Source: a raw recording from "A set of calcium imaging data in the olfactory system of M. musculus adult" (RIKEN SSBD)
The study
The authors use in vivo two-photon GCaMP imaging at several stages of the adult mouse olfactory system (sensory neuron cell bodies, their axon terminals in glomeruli, mitral/tufted cells) to compare activity during nasal airflow and during odors.

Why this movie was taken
It is one of a series of short scans of the dorsal olfactory bulb in an anesthetized mouse, recording ongoing activity with no odor listed. GCaMP3 (brighter when calcium rises) reports mitral/tufted cell dendrites in glomeruli. Both panels show the same 509 x 56 µm strip, 0.66 µm per displayed pixel. Top: lightly smoothed fluorescence in gray. Bottom: dF/F against the mean of the whole movie, blurred by 5 µm: black no change, red +12%, yellow +32%, white +60% or more, blue -10%, cyan -20%. There are 120 frames, 0.061 s apart, 0.0 to 7.3 s. Sniff times and airflow condition are unknown. Because the baseline is the movie mean, steady activity does not show; motion and bleaching are uncorrected. The recording was not chosen for its content and may be uneventful.

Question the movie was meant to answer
Without a listed odor, does calcium in mitral/tufted dendrites change over time, and if so where and with what timing?

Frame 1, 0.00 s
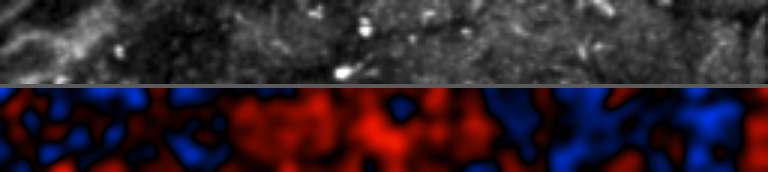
Mitral and tufted cells, the output neurons of the olfactory bulb, each send a primary dendrite into a glomerulus, where it branches into a tuft. There it receives glutamate from sensory axons that share one odorant receptor, while periglomerular and short-axon cells shape the response. Sister cells share this input and are coupled by gap junctions and glutamate spillover, so in other work a glomerulus's tufts often rise together. Sensory neurons can also respond to airflow itself, so bulb output can follow breathing without odor. GCaMP3 reports calcium entering the tufts through synaptic receptors and voltage-gated channels, and it smooths fast spiking. This recording asks whether such activity appears without a listed odor, and whether glomeruli share its timing.

At the start, the dendrites are unevenly active. A rounded neuropil territory left of the middle, roughly 70 µm wide and so probably one glomerulus (median diameter in adult mice about 78 µm, PMC12686850), averages about 4% above its movie mean, and the neuropil just beyond it reaches slightly higher, locally above 10%. Tufts farther right are mostly at or below their means, and the fibrous region at the far left is a weak patchwork near noise. Uniform bleaching would raise everything early, so this regional contrast hints at local calcium differences, though one frame cannot show whether they are rising or falling.

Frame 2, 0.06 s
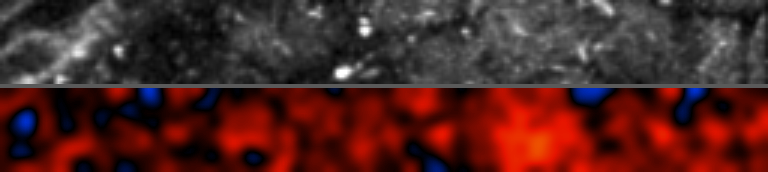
Mitral and tufted tufts right of the middle brighten together, which looks like the start of a calcium rise. Within one 61 ms frame, a block of neuropil about 70 µm wide, close to one glomerulus, goes from near its movie mean to about 9% above it, with parts near its lower edge reaching 15-18%. Neuropil farther right climbs almost as much, by about 6-8%, while the territory left of the middle simply stays about 5% high. Only part of the strip is therefore rising.

A rise this quick fits many sister dendrites receiving glutamate and firing almost together, because GCaMP3 brightens with a half-time near 35 ms (PMC4630588). The drive could be a sensory volley from airflow or intrinsic bulb bursting, but without sniff times I can't choose between them. Sideways tissue movement is a weak explanation, since processes shift by about 0.2 µm at most, though one step cannot exclude a small focus change. GCaMP3 loses half its signal in roughly 0.13 s at body temperature (PMC4630588), so real calcium entry should fade over the next two or three frames, whereas noise should vanish at once.

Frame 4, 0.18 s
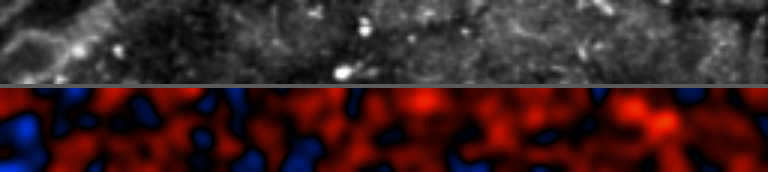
The tufts right of the middle let their calcium rise fade in steps rather than all at once. Their block is about 9% above its movie mean at 0.06 s, 6% at 0.12 s and 3-4% at 0.18 s. GCaMP3 loses half its signal in roughly 0.13 s at body temperature (PMC4630588), so this graded fall is what a brief, modest calcium event shared by sister tufts would leave. Random noise would not be expected to shrink so evenly across a glomerulus-sized block, although one event this small cannot settle it.

Neighboring tufts do not keep exact step. Far-right tufts peak one frame later, at about 8% at 0.12 s, and neuropil between the two blocks holds near 6% through 0.18 s, with spots near 15% that are now the highest in the strip. The left territory slides from about 5% to 1-2% over the same frames. Different glomeruli may receive their input at slightly different moments, but a single cycle of rise and fall does not yet show a shared rhythm.

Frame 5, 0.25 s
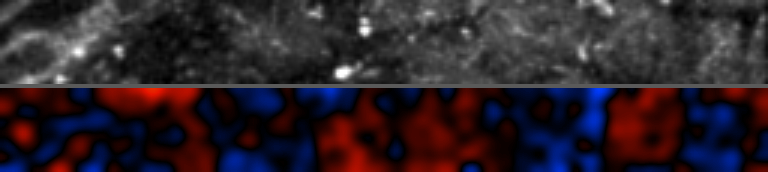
The tufts finish their decline. The weak excess across much of the bulb strip drops within one frame: the block right of the middle and the far-right tufts end 1-2% below their movie means, and the two hottest spots in the neuropil between them fall from about 15% to roughly 7% or less. The neuropil means fall by only 2-5%, a step that GCaMP3's decay allows, so this can be calcium leaving the dendrites after one brief event.

What remains is more orderly. A patch about 50 µm wide between the right block and the far-right tufts is still weakly and fairly evenly raised, by about 3%, with a sharp edge against neuropil below its mean. Because sister tufts share input, a glomerulus could lag its neighbors in this way, so the edge may be a glomerular border. The low strip runs beside bright processes, where a small tissue shift would also lower the signal, but those processes hold their position. Persistence or a repeat of the same edge would favor a glomerular difference.

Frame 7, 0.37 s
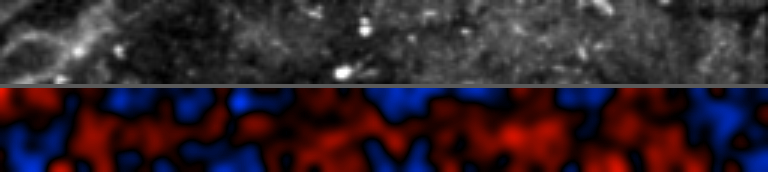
The tufts right of the middle pass through a low point and begin to rise again. At 0.31 s their neuropil, roughly 80 µm wide, averages about 4% below its movie mean, locally 9%, together with the far-right tufts at about 5% below. One frame later the right block is about 3% above, reaching 10-11% in its lower part, while the far right is still about 2% below. This repeats the order of the first event, in which the right block also led, and a second volley onto sister tufts would explain it. One repeat does not make a rhythm.

The patch between these two blocks dips least, to just under its mean, and is about 4% above at 0.37 s. It has lost its even excess, but it keeps behaving differently from both neighbors, which leaves the idea of a glomerular border open. The left half changes little during the swing, and processes shift by less than 0.2 µm, so a whole-field movement fits poorly. A small area of neuropil near the middle stays raised by about 6% from 0.25 to 0.37 s; it lies beside very bright processes, so slow calcium elevation there is just a guess.

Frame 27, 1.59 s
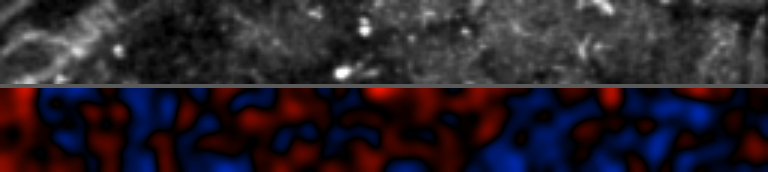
The tufts right of the middle now repeat their swing in a regular rhythm. Their neuropil is highest near 0.43, 0.80, 1.10 and 1.47 s and lowest near 0.61, 0.98 and 1.35 s, so one cycle takes about 0.35 s, or nearly 3 per second. Breathing in anesthetized rodents commonly runs at 2-4 Hz and drives bulb neurons without odor (PMC7378796), so airflow-driven glutamate probably paces it. The largest cycle goes from about 6% below the movie mean at 1.35 s to 8% above at 1.47 s, with parts near 17%, in a block about 70 µm wide. It fades at 1.53 s and is at its mean by 1.59 s. Far-right tufts join in, from about 10% below to 5% above.

The left territory hardly takes part, although the same tissue would move with each breath. The block also keeps the same left edge in successive cycles, as one glomerulus would. Both points favor calcium over movement, while sniff times are still missing. Separately, a small spot beside the far-left fibers stays about 7-12% high from 0.74 to 1.10 s, through more than one cycle. The tissue there is dim, so this may be local calcium or noise.

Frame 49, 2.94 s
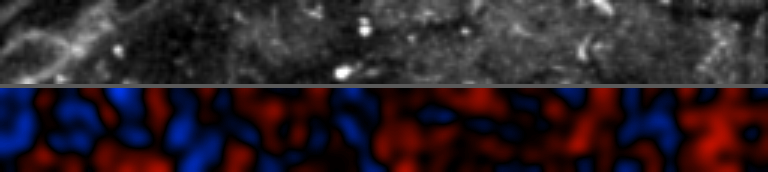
The tufts right of the middle keep cycling at nearly 3 per second, so a recurring drive, probably breathing, acts on them throughout this stretch. Their neuropil peaks near 1.78, 2.15, 2.52 and 2.82 s and bottoms near 1.66, 2.02, 2.39 and 2.70 s, with most swings of about 4-5% either side of the movie mean and a deeper low of about 7% at 2.39 s. At 2.82-2.88 s the block is about 4% above its mean, locally 11-12%, and by 2.94 s it is nearly back.

Far-right tufts follow the same beat but often stay up longer. Around 2.15-2.27 s they reach about 9% and remain raised for three frames while the right block has already fallen, so two territories in one field do not share exact timing. Glomeruli fed by different receptors could respond differently to the same breath. A slow accumulation of calcium is not seen, since each rise returns below the mean. The left half shows no comparable beat, and bright processes barely move, so breathing-linked movement of the whole tissue is a poor explanation, though I can't exclude a contribution.

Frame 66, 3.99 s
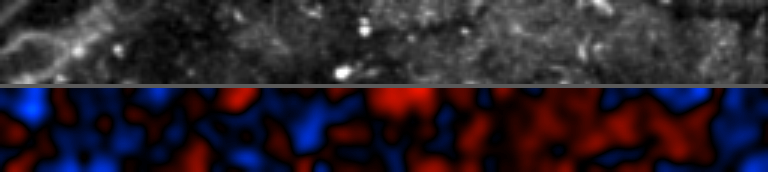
The tufts right of the middle continue the same fast beat, which strengthens the case that each breath drives them. Their neuropil peaks near 3.19, 3.56 and 3.86-3.93 s, with lows near 3.07, 3.37 and 3.74 s, so cycles still last about 0.35 s. The strongest peak is about 7% above the movie mean at 3.56 s, locally 15%. The block at 3.86-3.93 s averages 5%, spreads toward the middle along its upper edge and mostly fades by 3.99 s.

The block's left edge returns to nearly the same place in successive cycles. That fits a fixed border between territories with different input better than a random scanning shift. Far-right tufts rise to about 8% at 3.62 s, one frame after the right block, and sink to about 4% below by 3.80 s. GCaMP3, with a half-decay near 0.13 s, can follow that fall over three frames. Airflow-driven glutamate arriving at slightly different times in different glomeruli would produce these offsets. Without sniff times the airflow origin is still an inference.

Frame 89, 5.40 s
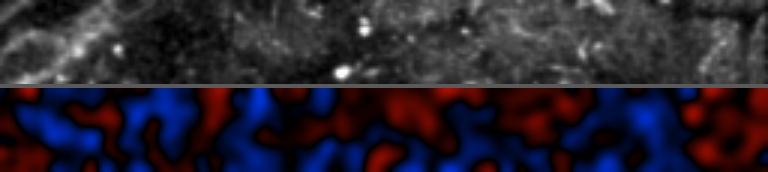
The tufts right of the middle keep the beat of nearly 3 cycles per second, with peaks near 4.29, 4.60, 4.97 and 5.28 s and lows near 4.11, 4.48, 4.85 and 5.15 s. The clearest cycle runs from about 7% below the movie mean at 5.15 s, locally 11%, to 4% above at 5.28 s, locally 11%, in a block about 60 µm wide. By 5.40 s it is back at its mean. The same glomerulus-sized territory takes part in the low and the high, as sister tufts sharing one input would. Far-right tufts peak at 5.34 s, one frame later, at about 7%, again behind the right block.

A slower dip is laid over the beat. From 4.11 to 4.23 s the left territory and much of the strip also fall by 2-4%, and the right-hand peak at 4.29 s is correspondingly weak. A drop shared by tissue that does not follow the beat need not come from one glomerulus's input; a broad fall in activity, a small focus change or a brightness change could cause it. The beat itself remains confined to particular neuropil, which favors breath-locked calcium there.

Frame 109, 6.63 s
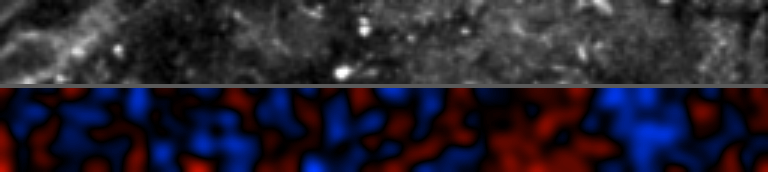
The tufts right of the middle continue the same beat and show no lasting calcium change. Their neuropil peaks near 5.64, 5.95 and 6.32-6.38 s and bottoms near 5.46, 5.83, 6.20 and 6.56 s, then is about 2% above its movie mean at 6.63 s. At 6.32-6.38 s the block is about 5% above, locally 12-13%, while far-right tufts reach their high one frame later, about 8% at 6.38 s. The interval of about 0.35 s has now held for more than a dozen cycles, which suits breathing under anesthesia. GCaMP3 decays fast enough to leave a ripple of a few percent at this rate, so the quick reversals do not need movement to explain them.

One small site behaves differently. At the edge of the left territory, neuropil about 16 µm across stays roughly 7-10% high on average, locally up to 17%, from 6.14 to 6.50 s. It holds through both the low and the high of the right-hand tufts, then fades. That suits local calcium in a few dendritic branches independent of the beat, though a small bright process shifting there could mimic it.

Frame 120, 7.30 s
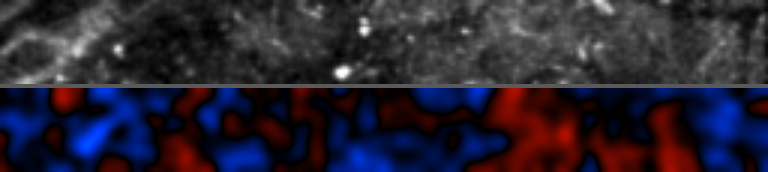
The tufts right of the middle go through two more cycles and start another as the recording ends, without a lasting calcium change. Their neuropil peaks near 6.69 and 6.99 s, sinks to about 6% below its movie mean at 6.87 and 7.18 s, locally 11%, and is about 2% above and rising at 7.30 s in a block near 55 µm wide. In all, this territory makes 21 cycles in 7.3 s, about 2.9 per second. Such regularity points to breathing, and its confinement to certain neuropil points to input reaching particular glomeruli.

The neuropil between the blocks and the far-right tufts are about 4-5% high at 6.99-7.05 s, locally 12-15%. They are still slightly raised at 7.12 s, when the right block has already dropped below its mean, and the far right is about 6% below by 7.24 s. Their later timing repeats what earlier cycles showed. Around 6.93 s the left territory and middle also fall by about 4-5%. That broader dip lies outside the rhythmic tissue and may be slow activity, focus or brightness. Airflow-driven calcium is therefore the best reading of the beat, but sniff times would be needed to prove it.

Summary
Mitral and tufted cells extend dendritic tufts into glomeruli, where axons sharing one odorant receptor excite them. Shared input and local coupling can bring sister tufts up together, and GCaMP3 reports a smoothed version of their calcium. In this movie, tufts right of the middle and at the far right rise and fall about 2.9 times per second from beginning to end. The right block makes 21 cycles, one per 0.35 s, usually 4-9% above its movie mean at the highs and 3-7% below at the lows. The rate suits breathing, which is commonly 2-4 Hz in anesthetized rodents and drives bulb neurons without odor (PMC7378796). The left territory starts about 4-5% high and soon fades, with no clear beat. Two broader dips, near 4.2 and 6.9 s, cross much of the strip. No lasting rise occurred.

Calcium is a better explanation than movement. The beat has glomerulus-sized territories with fixed borders, while nearby bright cells or processes outside them barely flicker and fine structures move with it by only about 0.04 µm. GCaMP3 loses half its signal in roughly 0.13 s at body temperature (PMC4630588), so a few-percent ripple at this rate is possible.

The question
Yes, fluorescence changes over time without a listed odor, and the place and timing are clear. The beat fills a block about 80 µm wide right of the middle, a narrower one at the far right, the weaker neuropil between them and a small patch near the middle. Cycles near 0.06, 0.80, 1.47, 3.56 and 6.32 s show it well. Other scans in the series carry a similar rhythm, at about 2.7-2.8 Hz, in other territories. Two points remain open: sniff times and airflow condition are missing, so airflow as the cause is an inference, and a small focus contribution is not excluded.

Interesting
1. The rhythm is about 5% in the right and far-right tufts but about 0.3%, or noise level, in the left territory. Glomeruli may differ in airflow sensitivity according to their receptor. Confidence in the rhythm and its borders is high; in a calcium origin, fairly high; in airflow as the cause, moderate. Record respiration and a calcium-insensitive red marker, then block nasal airflow while breathing continues through a tracheal tube.

2. Far-right tufts, and the weaker patches, follow the right block by about 20-30 ms, less than one frame but consistent throughout the recording. Inputs may reach glomeruli at different phases of the breath, or mitral and tufted dendrites, which lock to different sniff phases in other work (PMC7378796), may be mixed differently. Confidence in the lag is moderate to high; in its cause, low. Faster scanning aligned to measured sniffs would test it.

3. A site about 16 µm across at the edge of the left territory stayed raised from 6.14 to 6.50 s, through both phases of the right-hand beat. It could be local calcium in a few dendritic branches. Confidence is low, since such a clear event was seen there once and a shifting bright process could mimic it. Sparse labeling, volumetric imaging and glutamate-receptor blockers would test it.

